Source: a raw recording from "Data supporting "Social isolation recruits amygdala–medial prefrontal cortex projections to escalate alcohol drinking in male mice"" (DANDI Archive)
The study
The authors image neurons of the basolateral amygdala (BLA) or medial prefrontal cortex in male mice before or during social isolation, in drinking and resident-intruder tasks. They ask how isolation and the BLA-prefrontal pathway affect alcohol drinking and neural responses to alcohol and social contact.

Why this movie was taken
It is one of many recordings, collected to compare days with and without stimulation, before and after isolation. Freely moving C57BL/6J male M2-3, isolated 14 days, is in its home cage with an unfamiliar juvenile, added roughly 50 s before the clip and present throughout. One-photon miniscope imaging of prelimbic cortex through a GRIN lens; GCaMP7f (hSyn promoter) brightens when a neuron is active. Red light at 20 Hz stimulates Chrimson-expressing BLA axon terminals in this cortex; the clip lies within the 5-min stimulation period. Left: background-filtered fluorescence. Right: the same field, each pixel minus its 25th percentile in the clip (a difference, not dF/F). 200 frames, 0-59.7 s, about 0.3 s apart, each averaging 3 raw frames. Scale and social contact times are not recorded; behaviour is not shown. No motion or bleaching correction by the clip's makers; the clip has no stimulation-free baseline.

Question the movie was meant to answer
Does prefrontal neuronal activity change over time during a juvenile encounter with BLA terminal stimulation, and if so, where and when?

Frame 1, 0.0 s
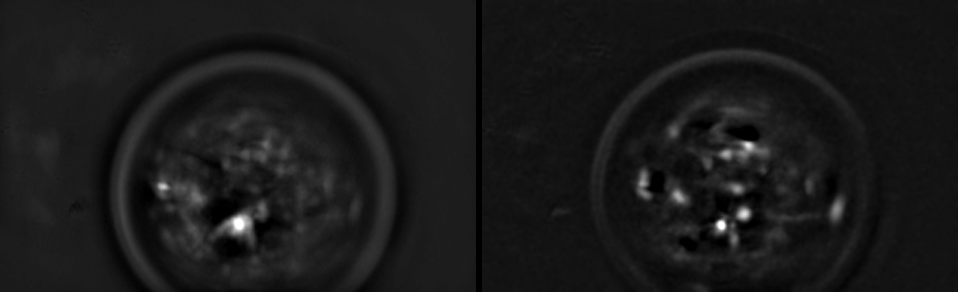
The prelimbic cortex viewed through this lens contains excitatory pyramidal cells and local inhibitory interneurons, and hSyn can drive GCaMP7f in both. When a neuron fires, calcium enters through voltage-gated channels and the indicator brightens, then fades as calcium is cleared, within a second or less after a brief burst in other preparations. BLA axons here carry Chrimson, so each red pulse should make their terminals release glutamate. In slices of this cortex, that input excites pyramidal cells and also recruits interneurons that inhibit them [PMC4804386], so 20 Hz drive could raise some cells and quiet others. Social cues from the juvenile reach the same circuit, and the experiment asks how activity evolves under both influences.

Stimulation and the encounter are already under way, so this is not a resting state. Activity appears sparse and uneven: a handful of compact, soma-sized spots, strongest in two neighbouring cells in the lower centre, stand above their own low level for the clip, while most of the field stays dim. These are probably neurons with raised calcium. Dark patches beside some of them could be cells quieter now than their own low level, or displaced tissue, since the lens rim also survives the subtraction. One frame cannot separate these readings, or BLA-driven from social activity.

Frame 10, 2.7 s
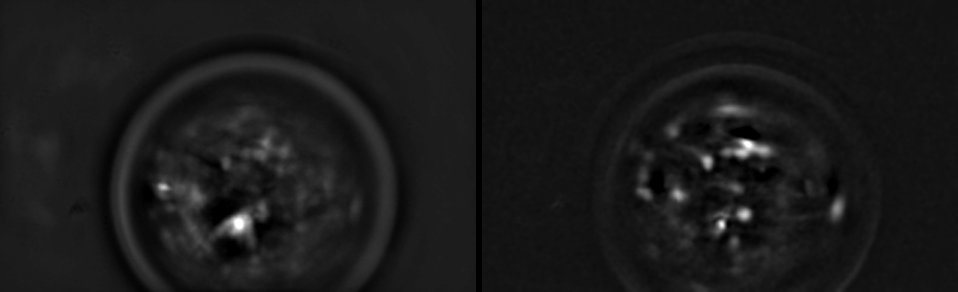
One neuron in the upper-middle field, left of the bright upper cluster, probably fires a burst here. Its teardrop-shaped soma is faint at the start, brightens over roughly the first second and is still bright at 2.7 s. It holds its place and stays bright while the lens-rim residue flickers, and it also emerges in the filtered fluorescence, so calcium entry explains it better than displacement. GCaMP7f should fade within about a second of a single brief burst, so the plateau suggests continued firing. Sustained BLA glutamate release could support that, but so could social input.

The upper cluster also strengthens, its upper spot most sharply between 1.8 and 2.4 s. The tissue moves by only a few percent of a soma's width, too little to produce such a gain, so one or more neighbours are probably recruited. The brighter of the two lower cells weakens, mostly by 2.7 s, when the rim residue moves inward and the cell's outline distorts. It sits on the steepest bright edge in the field, where small movements matter most, so I would not call it inhibition. Activity is being redistributed among a few cells rather than rising everywhere.

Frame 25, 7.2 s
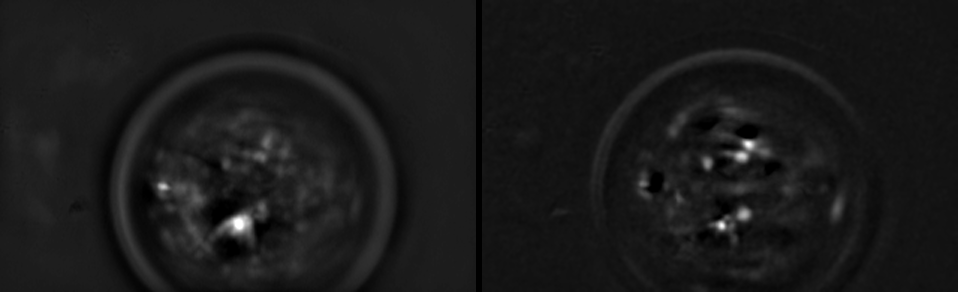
The local circuit keeps handing activity between a few cells. The teardrop neuron is brightest early, then dims gradually until 7.2 s without vanishing. That is slower than GCaMP7f usually fades after a brief burst, so its firing may be tapering through spike-frequency adaptation, local inhibition or weakening input; slow calcium clearance after a strong burst would look the same. A soma inward from the dark patch near the left edge also fades smoothly, losing more than half of its signal by about 6 s.

The upper cluster now separates into two compact spots. The upper one is already strong, while the lower brightens through about 4.8 s as the cluster's right-hand extension dims. Opposite changes in adjacent spots, far larger than the slight tissue movement could give, point to neighbouring neurons with different calcium time courses. The lower-centre pair persists, the right cell fading slowly, with no sign of lasting silencing.

Such staggered changes under a steady 20 Hz train suggest that cells differ in BLA drive, inhibition or social input; the clip cannot tell which.

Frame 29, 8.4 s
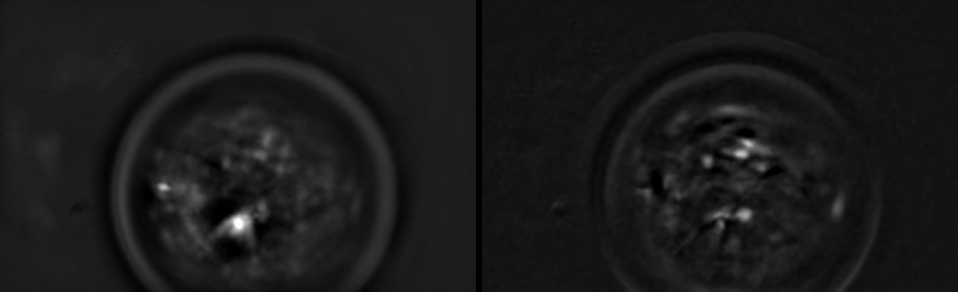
The circuit recruits one new cell here, while the mouse probably moves. A soma at the lower right of the upper cluster is silent at 7.5 s, first shows at 7.8 s and climbs in every frame to 8.4 s. A displacement that happens once and then holds would give a single step, so calcium entry is the better explanation. The cluster's upper spot, already fading before the shift, keeps dimming through it, so its firing is probably tapering. The teardrop neuron and the cluster's lower spot stay compact, their calcium still raised.

The other abrupt change, between 7.5 and 7.8 s, is mechanical. The lens rim and the tissue move within one frame, in opposite directions, as expected if the brain shifts slightly under the lens. The tissue moves by only a few percent of a soma's width, enough to redraw steep bright edges but not to create or erase a soma. In the lower pair, the left cell lies on such an edge and breaks into streaks while its right neighbour stays round, so this is not inhibition.

A response to BLA input or to the juvenile cannot be assigned from this step.

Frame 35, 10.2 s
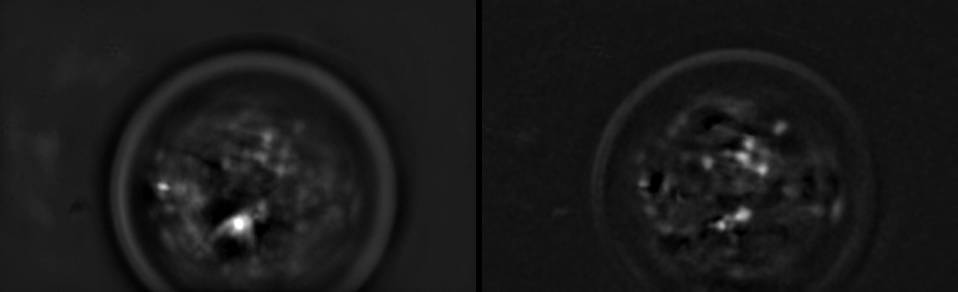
A previously quiet neuron, beyond the upper right of the cluster, becomes active here: its round, isolated soma is absent at 8.7 s, faint at 9.0 s, clear by 9.3 s and near its plateau by 9.9 s. It also emerges in the filtered fluorescence and has no dark partner, so calcium entry is more likely than displacement. A climb over several frames suggests a train of spikes summing in GCaMP7f rather than one spike. Because BLA stimulation was already running, this late recruitment probably needed something extra, such as social input, local excitation or relief from inhibition.

A second soma at the cluster's lower right also brightens, probably through activity, though a dark patch beside it fades at the same time as the tissue drifts. The rim residue nearly vanishes by 9.6 s, then returns on the opposite side, while the left lower cell regains a compact outline. That recovery supports displacement, not inhibition, as the cause of its earlier distortion. The teardrop neuron stays active.

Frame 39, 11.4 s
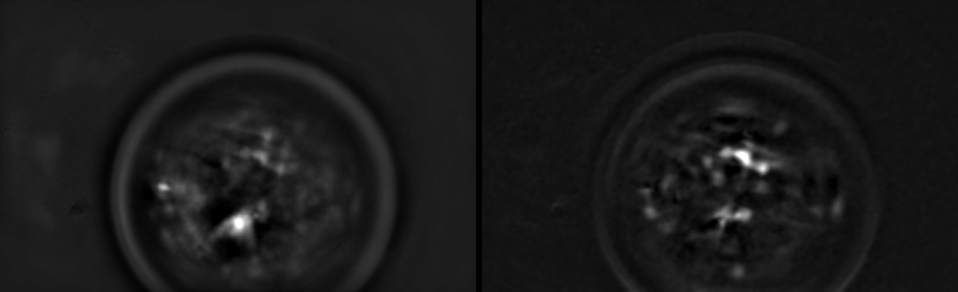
The cluster's middle neuron, between its upper spot and lower-right soma, is probably firing more strongly. It keeps brightening from 10.8 to 11.4 s, after the lens rim has settled from another shift, so continuing displacement explains the rise poorly. Its left neighbour also strengthens, which could reflect shared input or simply overlapping out-of-focus fluorescence.

Meanwhile the recently recruited isolated soma fades over a second or two while staying in place. That matches calcium clearance after its firing slowed or stopped, although BLA stimulation continues; its recruitment was a transient bout. The teardrop neuron remains visible but dim. The cluster's upper spot goes on losing signal across the whole interval, before and after the shift, so its bout is also ending; the tissue movement only smears what is left of it.

Compact spots below the teardrop and below the lower pair emerge by 10.8 s and persist. They may be newly active cells, but they appear during the shift and are less certain. The left lower cell's return to streaks accompanies that shift, so it does not indicate inhibition.

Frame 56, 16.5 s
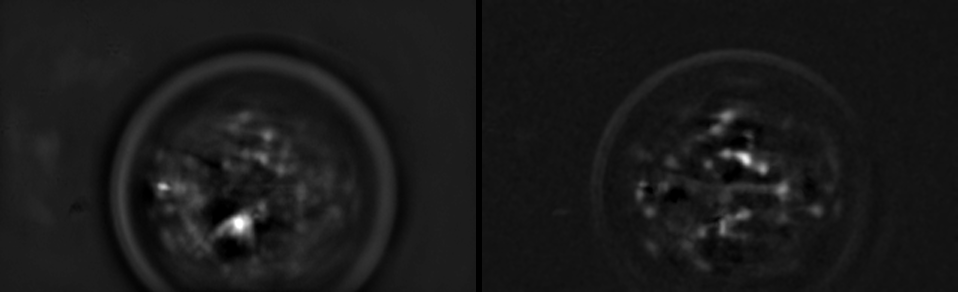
A neuron on the right side of the field probably begins firing late in this interval: its round soma is clear at 16.5 s, at the end of a long straight line running back toward the field centre. The line, faint at 14.7 s and strongest with the soma, could be its dendrite filling with calcium as spikes spread into it. Prelimbic apical dendrites run toward the midline, so they can lie flat in this view. A vessel edge is the alternative, as the lens rim shifts again at 16.5 s. A second soma, farther toward the right edge, brightens from 14.4 to 15.0 s and then eases.

The main cluster peaks near 12.3 s, then its three somata dim together over about four seconds. Firing may be tapering through adaptation, inhibition or weaker shared input, though slow calcium clearance could give the same course. The teardrop neuron briefly revives, then fades too.

Two spots above the cluster strengthen from 12.3 to 13.8 s, by far more than the slight tissue movement could produce, so both are probably active neurons; the right one later fades. Beyond the left one, a third soma starts to climb from about 15 s. The compact spots below the teardrop and lower pair disappear, so they were transient at most.

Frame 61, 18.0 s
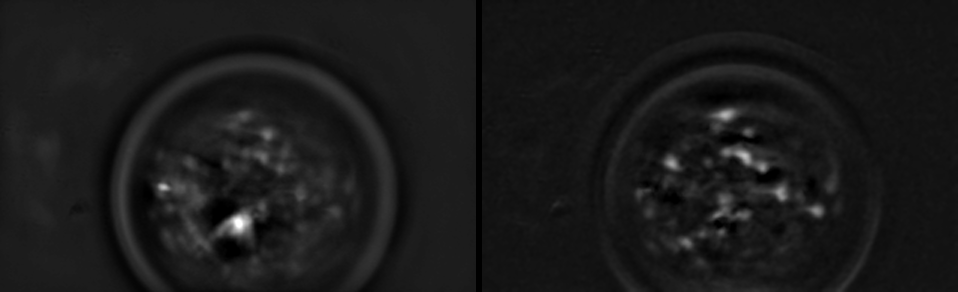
A soma toward the left edge, well beyond the teardrop neuron, probably fires its first clear burst here. Its signal climbs steadily from about 16 s through 18.0 s, while the lens rim shifts one way, nearly vanishes, then shifts the other way. A rise that ignores those reversals fits summing calcium better than displacement. The teardrop neuron is a separate cell and keeps fading. Recruitment this late in a continuous 20 Hz train suggests that the trigger was something extra, perhaps social or local input.

Above the cluster, the third soma strengthens until 17.7 s as its lower-left neighbour fades. The cluster's middle soma dims across the interval, too steadily for the tissue shift at 17.7 s alone.

The right-side soma peaks near 17.4 s and then begins to dim, while its long line shrinks to a short stub. Thin dendrites clear calcium faster than somata, so this could be a decaying dendritic signal, but a vessel edge moving with the tissue remains plausible. The outer right-side soma rises again, to nearly double, in its second bout. The spot returning above the cluster's right end has a dark partner, but gains more than the tissue movement predicts, so some activity is likely.

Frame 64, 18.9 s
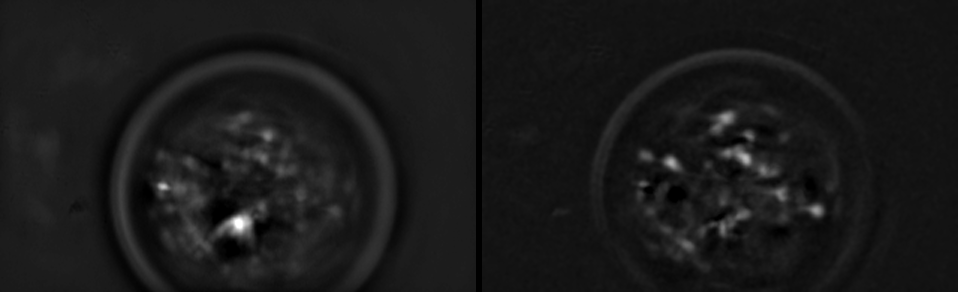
The newly active soma beyond the teardrop stays bright: its signal crests at 18.6 s and slips only slightly by 18.9 s, with no break as the tissue shifts. With GCaMP7f, a crest this soon after a two-second climb suggests spikes were arriving almost to the end of the interval. On the right, two neighbours diverge: the outer soma crests in its second bout while the line-bearing one goes on fading. The same 20 Hz drive therefore does not hold them together.

A neighbour still nearer the left edge is probably joining in. Its spot is absent at 18.3 s, faint at 18.6 s and stronger at 18.9 s. The tissue moves too little to produce that gain, so calcium entry is likely although the rise begins with the jump. Signal also appears just right of and below the cluster's lower-right soma. Shared local or BLA input is only a guess.

Above the cluster, what looks like one spot splitting into two diagonal lobes is two neighbouring somata, the upper one fading while the lower one regains signal. The lower pair becomes streaky again in step with the rim, so that shows neither recruitment nor inhibition. The cluster's middle soma remains bright, without clear silencing.

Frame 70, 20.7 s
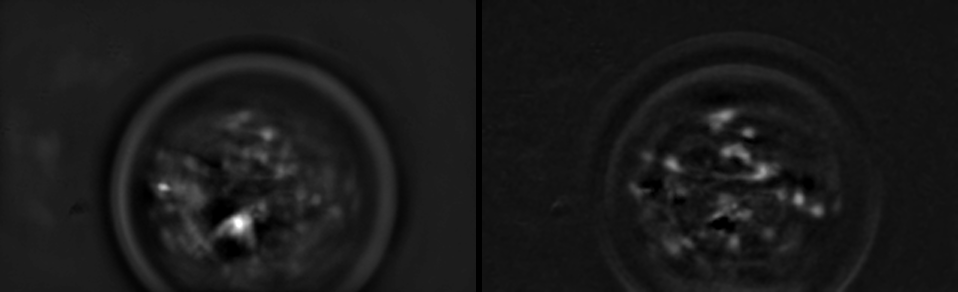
A right-side neuron probably begins firing here, between the outer active soma and the fading line-bearing soma. It is barely detectable at 19.2 s, faint at 19.5 s and climbs through 20.4 s while the lens rim shifts back and forth, so summing calcium fits better than displacement, although a dark patch lies beside it. Recruitment this late in the 20 Hz train again suggests that local or social input helps set when a cell responds.

Just below the cluster's lower-right soma, a neighbouring soma brightens steadily, and a thin line runs from it toward the active soma near the left edge. Its centre lies most of a soma's width below the earlier cell, so it is probably a different neuron. The line could be a calcium-filled dendrite of either cell, but a vessel edge is plausible too, since it borders a darkening band. The cluster's middle soma and the left-side soma dim modestly without falling silent.

A spot below the lower pair reappears by 19.8 s and persists, possibly a cell firing again. The deepening dark patch within that pair at 20.7 s accompanies a rim shift, so it does not show inhibition.

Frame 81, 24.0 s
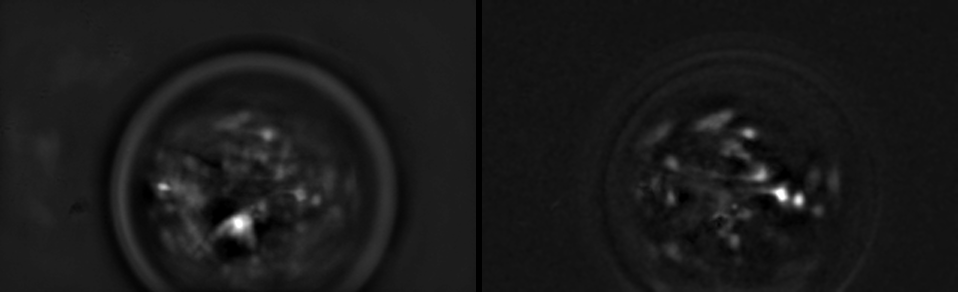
The line-bearing right-side neuron probably fires again here, and more strongly. Its soma, faint since its first bout near 17 s, stays low through 22.2 s, is clear at 22.8 s and is still brightening at 24.0 s, when it is among the brightest objects in the field. It also emerges in the filtered fluorescence, and the climb continues as the lens rim settles, so summing calcium fits better than displacement. A tapering process toward the field centre brightens along with the soma in both bouts, which strengthens the dendrite reading over a vessel edge.

Its middle neighbour keeps strengthening to 24.0 s, while the outermost right-side soma fades over a few seconds. Neighbours thus start and stop separately under continuing 20 Hz drive; local inhibition or adaptation could contribute. Above the cluster's right end, another soma brightens about threefold by 22 s and then holds. The soma below the cluster's lower-right cell peaks near 22.5 s before weakening, and the cluster's middle soma and the left-side soma dim further.

The elongated patches near the lens edge look stretched along the rim, so they are insecure as new activations.

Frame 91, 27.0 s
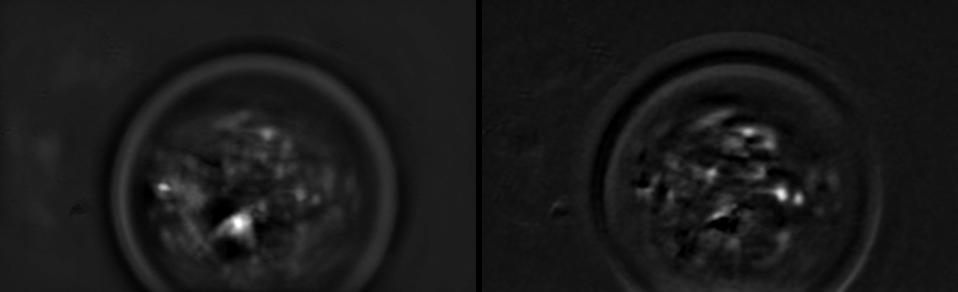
A neuron just below the teardrop neuron's site probably begins its first strong bout here: a soma with a tail is barely visible at 24.6 s, climbs to a peak near 26.1 s, then dims slightly. It sits about a soma's width below the earlier cell, so it is probably a neighbour rather than the teardrop neuron itself. A second neuron, right of the cluster's upper spot, follows almost the same course. At 26.1 s the lens rim is nearly back to its 24.0 s state, yet both somata are bright, so summing calcium explains them better than displacement. Their near-synchrony could reflect shared local, BLA or social input. A fainter spot below the right-side pair also appears and outlasts that realignment, so it may be another weakly active cell.

Meanwhile the two bright right-side neurons and the soma below the cluster's lower-right cell fade gradually, too slowly for abrupt silencing. The thin line from that last soma has largely gone by 26.1 s despite the realignment, which favours a calcium-filled dendrite over a vessel edge.

The lower pair's dark gap shrinks at 26.1 s and deepens again by 27.0 s with the rim, so it reflects movement, not inhibition.

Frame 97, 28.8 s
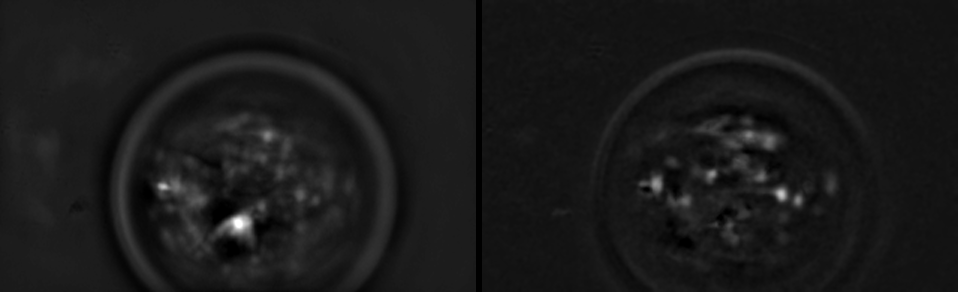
Several prelimbic neurons probably hold raised calcium at once here, and the circuit gives its clearest view so far: the lens-rim residue almost vanishes from 27.6 to 28.5 s, so displacement should contribute little. The soma below the teardrop site, two somata in the cluster's upper part and the right-side pair all stay bright through this window. Most change slowly, so firing is continuing or calcium is clearing slowly after it; the upper spot gradually dims. The brighter right-side soma keeps its thin process toward the field centre, again consistent with a dendrite.

Near the left edge, one soma strengthens through about 28.2 s, as does a weaker one beside it. Both first emerge as the tissue settles, but further brightening while it is steady favours calcium entry. The stronger one's dark partner at 28.8 s returns with the rim shift.

The lower pair shows little excess signal in this window. The right cell has faded smoothly since the start, regardless of rim reversals, so its early signal was probably real calcium. The left cell lies on a constantly bright edge and changes with nearly every rim shift, so its fast changes are mostly movement.

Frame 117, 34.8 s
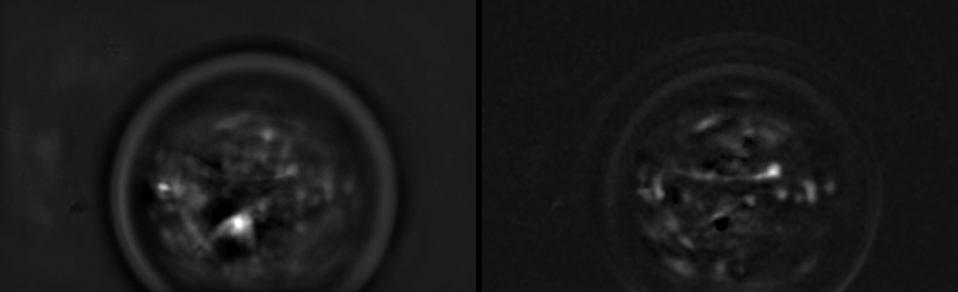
A pyramidal-like neuron above the right-side pair fires strongly here and probably fills its main dendrite with calcium. A faint elongated signal at 30.9 s becomes a bright soma with a tapering stalk by 32.7 s, joined to a thin process running across the field past the soma below the teardrop site. Both persist to 34.8 s as the lens-rim residue weakens and then reverses, and the process also emerges in the filtered fluorescence, so a calcium-filled apical dendrite is more likely than a vessel edge. Back-propagating spikes or dendritic calcium spikes could supply the calcium. The process follows the track of the line seen near 21 s, so that line may have been the same dendrite or a parallel one. The soma itself lies farther right than the cells active then, and showed only a weak signal near 19.5 s.

The brighter right-side soma fades over several seconds, while a soma nearer the right lens edge brightens from 31.5 to 33 s. The soma below the teardrop site also dims, though its remaining signal now overlaps the process. The deepening hole in the lower pair changes with tissue or focus movement, so it does not securely show inhibition.

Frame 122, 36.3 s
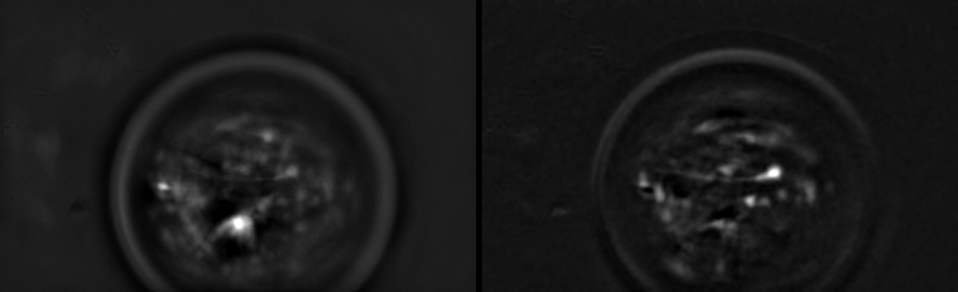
The pyramidal-like neuron above the right-side pair probably keeps firing: its soma brightens by roughly 40% by 35.7 s and its proximal stalk strengthens too, then the soma slips slightly. Its long process holds about the same signal along its length, slightly stronger around 35.7 s and near its earlier level at 36.3 s. A somatic rise without a matching rise in the thin dendrite could mean that the added spikes invade it weakly, but the process is faint and the tissue shifts at 35.4 s, so the comparison is rough.

Two neurons below and left of this soma join in. The left one is already faint at 34.8 s and keeps strengthening to 36.3 s; its right neighbour emerges at 35.1 s, peaks near 35.7 s and is already fading by 36.3 s. Both stay compact and gain far more than the slight tissue movement could produce, so calcium entry is the likely cause. A soma above the mid-process also climbs steadily from about 35.4 s and is probably another recruit.

The lower pair's dark hole vanishes with the shift, confirming that it was not inhibition.

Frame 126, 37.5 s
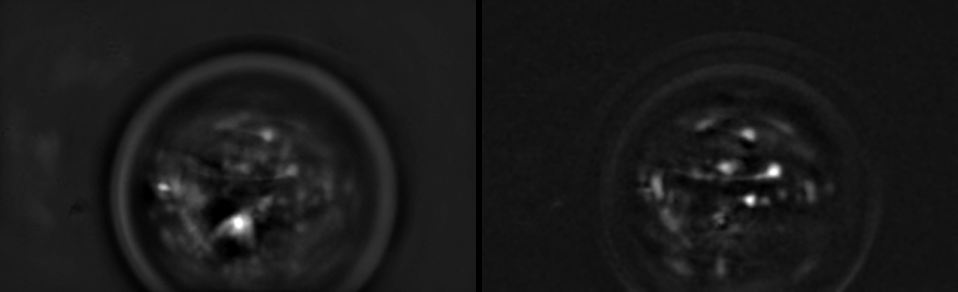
A neuron above the mid-process of the pyramidal-like cell keeps firing more strongly here. Its soma brightens without a break through 37.5 s, after the lens-rim residue has largely faded, so calcium entry explains it well. The upper cluster neuron also gathers from a smear into a compact soma by 36.9 s and then strengthens. Settling tissue probably sharpened it first; the later gain, too large for that movement, suggests added firing.

The pyramidal-like soma dips slightly, then recovers by 37.5 s, so spikes probably continue. Of the two neurons below it, the left keeps strengthening through the realignment, while the right loses about half of its short-lived signal by 37.2 s and then begins to turn up again. Its smooth decline fits a brief calcium transient rather than displacement. A soma near the left edge starts to climb from about 36.9 s.

Several neighbours are thus raised together, which could reflect shared BLA, local or social input. The rearrangement around the lower pair follows the tissue shift and shows no inhibition.

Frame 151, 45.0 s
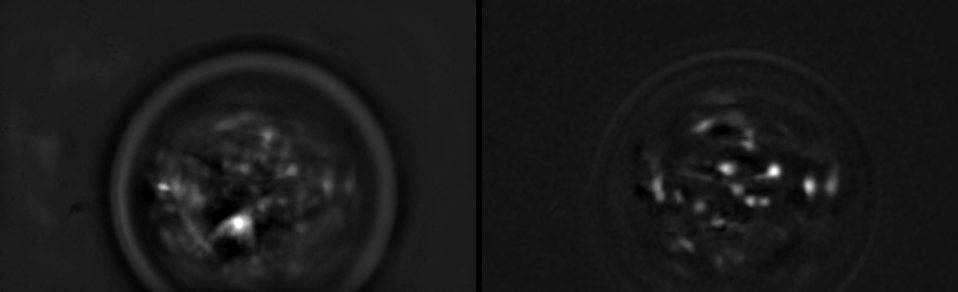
Several prelimbic neurons surge almost together from 37.5 to 39 s, the largest joint rise so far. The right cell of the pair below the pyramidal-like neuron brightens about fourfold, and its left neighbour, the pyramidal-like soma, the soma above the mid-process, one near the left edge and one well below the lower pair all climb to peaks between 38.7 and 39 s. The tissue shifts near the end of the surge, but far too little to produce it. Shared input is a natural explanation, whether BLA-driven, local or social, and the clip cannot say which.

Most of these cells then dim over seconds, as firing tapers or calcium clears. The pyramidal-like soma instead rises again near 42.6 s before fading, and its stalk and long process weaken late. Two cells near the right lens edge brighten in turn: the inner one is clear by 39.6 s, the outer by about 41 s, and both stay bright to 45.0 s. Another soma, between the mid-process neuron and the pair, is absent at 41.4 s, bright at 42.6 s and fading by 45.0 s. The upper cluster's upper spot fades as its lower neighbour emerges.

Continuous 20 Hz drive thus coincides with a joint surge followed by staggered bouts, not uniform excitation.

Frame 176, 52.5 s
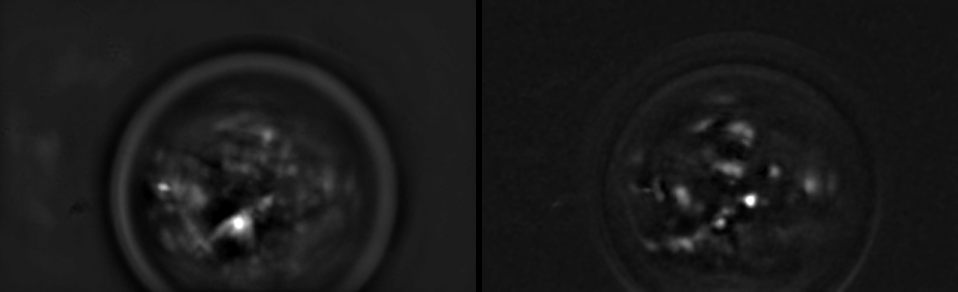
The left cell of the pair below the pyramidal-like neuron probably starts a strong second bout. Its soma dims until about 48.6 s, then climbs through 50.1 and 51.3 s to become the brightest cell at 52.5 s. It also emerges in the filtered fluorescence, and its rise continues through rim shifts in both directions. Its adjacent right neighbour keeps fading, so neither displacement nor stronger drive to all cells explains the rise; cell-specific input or release from inhibition could.

Earlier bouts wind down. The pyramidal-like soma fades over several seconds; its stalk fades faster and is largely lost, with the long process, by about 50 s, consistent with fewer spikes invading the dendrite. The soma above the pair disappears by about 49 s. The upper cluster's right-hand neuron brightens again to a peak near 47.7 s, then weakens.

Two left-side somata brighten together from about 46.5 to 47.7 s, by much more than the tissue movement could give, so they are probably recruited. From 51 s the left cell of the lower pair and a branching streak below it also strengthen while the rim is nearly steady, which suggests real calcium there too, perhaps in that cell and its processes or in neighbours.

